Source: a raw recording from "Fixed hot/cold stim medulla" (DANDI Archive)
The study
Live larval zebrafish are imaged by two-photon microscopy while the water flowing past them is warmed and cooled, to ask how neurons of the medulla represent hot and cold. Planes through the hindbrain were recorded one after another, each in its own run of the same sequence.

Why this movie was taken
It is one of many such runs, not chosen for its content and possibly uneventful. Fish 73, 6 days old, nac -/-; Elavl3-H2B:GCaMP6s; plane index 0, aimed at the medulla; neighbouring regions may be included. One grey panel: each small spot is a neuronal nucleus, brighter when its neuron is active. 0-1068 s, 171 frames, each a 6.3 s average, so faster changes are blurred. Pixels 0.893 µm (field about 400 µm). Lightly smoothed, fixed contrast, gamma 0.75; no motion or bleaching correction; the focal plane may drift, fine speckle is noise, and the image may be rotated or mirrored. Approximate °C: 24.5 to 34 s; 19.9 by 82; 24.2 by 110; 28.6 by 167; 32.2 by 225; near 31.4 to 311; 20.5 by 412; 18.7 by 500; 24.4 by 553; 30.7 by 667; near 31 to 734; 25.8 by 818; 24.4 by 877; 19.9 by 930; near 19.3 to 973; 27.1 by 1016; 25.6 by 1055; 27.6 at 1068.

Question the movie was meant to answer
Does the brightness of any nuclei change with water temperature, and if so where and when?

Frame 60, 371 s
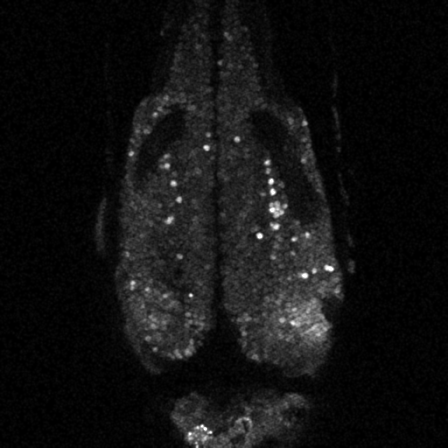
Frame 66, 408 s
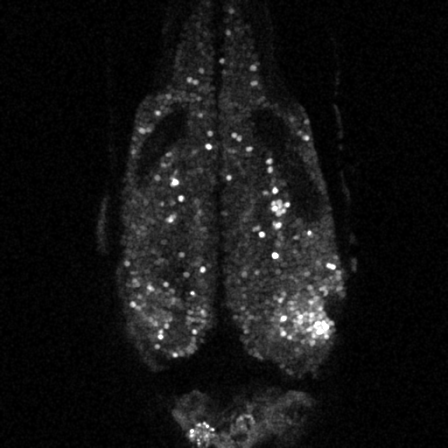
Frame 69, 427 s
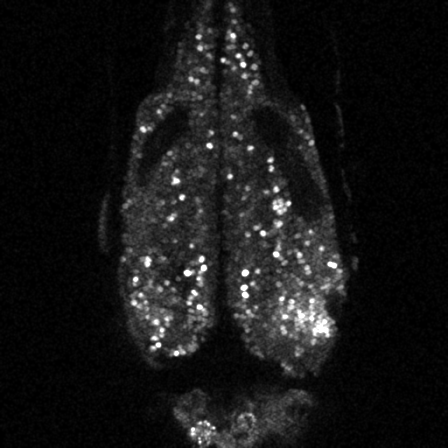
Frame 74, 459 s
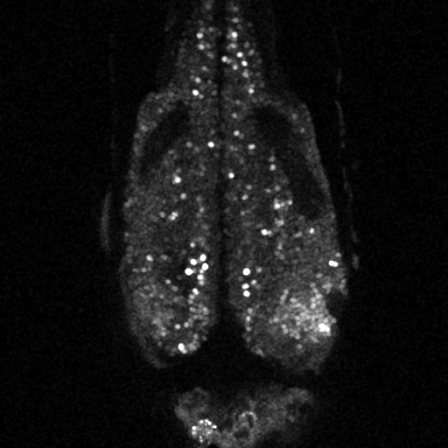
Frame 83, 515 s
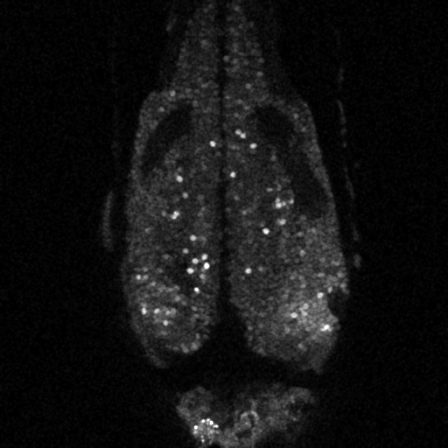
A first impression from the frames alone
The smaller lateral group fires about one interval after shared bursts, at many temperatures. Lining up the events shows a repeated delay: burst 289 s then lateral firing 302 s; 540 then 547; 716 then 729; 854 then 867; 999 then 1011 s. An earlier weak case is 163 then 176 s. The delay is roughly 7-13 s, in water from about 24 to 31 °C, and the group is mostly quiet during the burst itself. This looks less like temperature coding than a delayed after-response: rebound from inhibition during movement, or a signal of recent self-motion. Slow nuclear sensor kinetics alone would not explain it, because margins and columns report the same burst earlier. At 603 s the group flickers without a preceding burst, so the rule is not exclusive.

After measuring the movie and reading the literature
Delayed firing after bursts is not a rule
A small group of hindbrain neurons in a young zebrafish sometimes lights up just after a shared burst of activity, but counted over all 16 bursts found outside the cold periods this happens about as often as at random moments.

A larval zebrafish hindbrain was imaged while the water was slowly warmed and cooled. Columns of nuclei and the margins light together in brief bursts, often in blurred or displaced frames, which suggests swims or struggles (inferred). The first reader proposed that a small lateral group at the broad end fires 7-13 s after them. Two tests of the cause, tail recording and a red focus marker, cannot be run here. The main runnable test, averaging around every burst, came out against the claim.

The sightings are genuine: discrete left lateral nuclei are bright at frames 48-49, 88, 116-118, 138-139 and weakly 162. But sixteen bursts lie outside the cold periods. The group exceeds one noise unit within two frames after 6 of 16, against 33 of 114 warm frames (p=0.65 for the mean). Allowing three frames, using burst-free comparison frames, or only hot water does not help (p=0.73-0.96). The reader's five events are suggestive (p=0.06, or 0.026 in a 7-nucleus group); the other eleven are below chance (p=0.96). Twelve nuclei chosen on the claimed frames fail on held-out bursts (p=0.90). A response of amplitude 1.5 after every burst would be detected with 98% power, but one of 0.5 with only 27%, so a weak or occasional response is not excluded.

The region does dim at the burst frame, in 13 of 16 bursts where 49% is expected. Movement-related suppression is known in the zebrafish tectum (PMC10667368). However, the dip is larger in shifted frames (-8.6%, n=10) than in low-shift frames (-4.6%, n=6). The tissue at the bottom also dips slightly, by about 1%, including in low-shift frames. Other planes show no clear burst-frame dip. Suppression is therefore unproven. Averaging 15 raw frames per movie frame, with no motion correction in the movie, could produce part of the dip through blur or focal shift, which my in-plane registration cannot remove. It also hides the order of events within 6.3 s, which matters for the 540 to 547 s case.

Planes 2 and 3 of the same fish show no delayed excess over 14-23 bursts each. Fish 62 has weak positive values at lags 2-3 (lowest p=0.03, uncorrected, regions matched by eye), which I count against my reading but not as replication.

The group also brightens in the cold periods. The delayed after-response is best read as selected coincidence. The record reports no such result, no source paper was found, and nothing new is established.

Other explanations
1. Movement-linked suppression with return to baseline (about 20%, may coexist). For: dip in 13 of 16 bursts; four active pre-burst frames fell by 1.34 on average against 0.10 in 28 others, though two of the four (frames 22 and 136) fell only partly or slightly. Against: dip is -8.6% in 10 shifted events and -4.6% in 6 low-shift events (p=0.047); the supposed control tissue at the bottom also dips (-1.1%, p=0.003; -1.04% in low-shift events, p=0.0006), which points to an optical or focal part; the plane 2, plane 3 and fish 62 nucleus traces show no significant dip at the burst frame beyond their own pre-burst level.
2. Rebound or recent self-motion in the whole group, as stated (about 3%): no excess at lags 1-3.
3. Response after only some kinds of movement (about 10%): compatible with 6 of 16, untestable without the tail.
4. Slow sensor response to a synchronous burst (about 5%): the 540 to 547 s case is one frame apart, and 6.3 s averages cannot order events within a frame.
5. Refocus causing the late brightening (about 5%): sharp discrete nuclei at 116-118 argue against it as full cause; no focus marker.

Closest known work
PMC10667368 (opened, passages only), nearest to the dip: corollary discharge inhibits tectal neurons during swimming and may leave them more sensitive right after. Differs: tectum, patch clamp, faster timescale, no thermal stimulus.
PMC6134141 (opened, passages only): hindbrain imaging with tail recording at 5-6 dpf; separates swim-locked from stimulus-locked clusters, with suppression during moving visual stimuli mostly in cerebellum. Differs: visual drive, tail measured; no post-burst group in the passages read.
PMC6947483 (abstract only): motor behaviour inhibits lateral-line hair cells; periphery.
PMC5608914 (abstract only): self-oscillating hindbrain population; here left and right lateral traces correlate positively (0.43), not in alternation.
Left as new: nothing established.

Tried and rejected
Delayed response in three group definitions, a best-case set, four lag windows, burst-free comparison frames and hot water only: rejected. Left-right alternation: rejected, correlation +0.43 warm, +0.39 quiet. Right upper group rises at lag 1 (p=0.011; p=0.010), uncorrected, following a dip: not claimed. Plane 3 box means stay high at lag 1 (p=0.019 and 0.004, only 4 bursts, one very large), but with 14-20 bursts no excess remains. Fish 62 excess at lags 2-3 (lowest p=0.03 among many tests, regions matched by eye, some bursts near cold): not claimed.
Main-movie bursts were defined by one threshold with one event (47) added by hand because it was claimed and event 87 used as onset rather than 86.

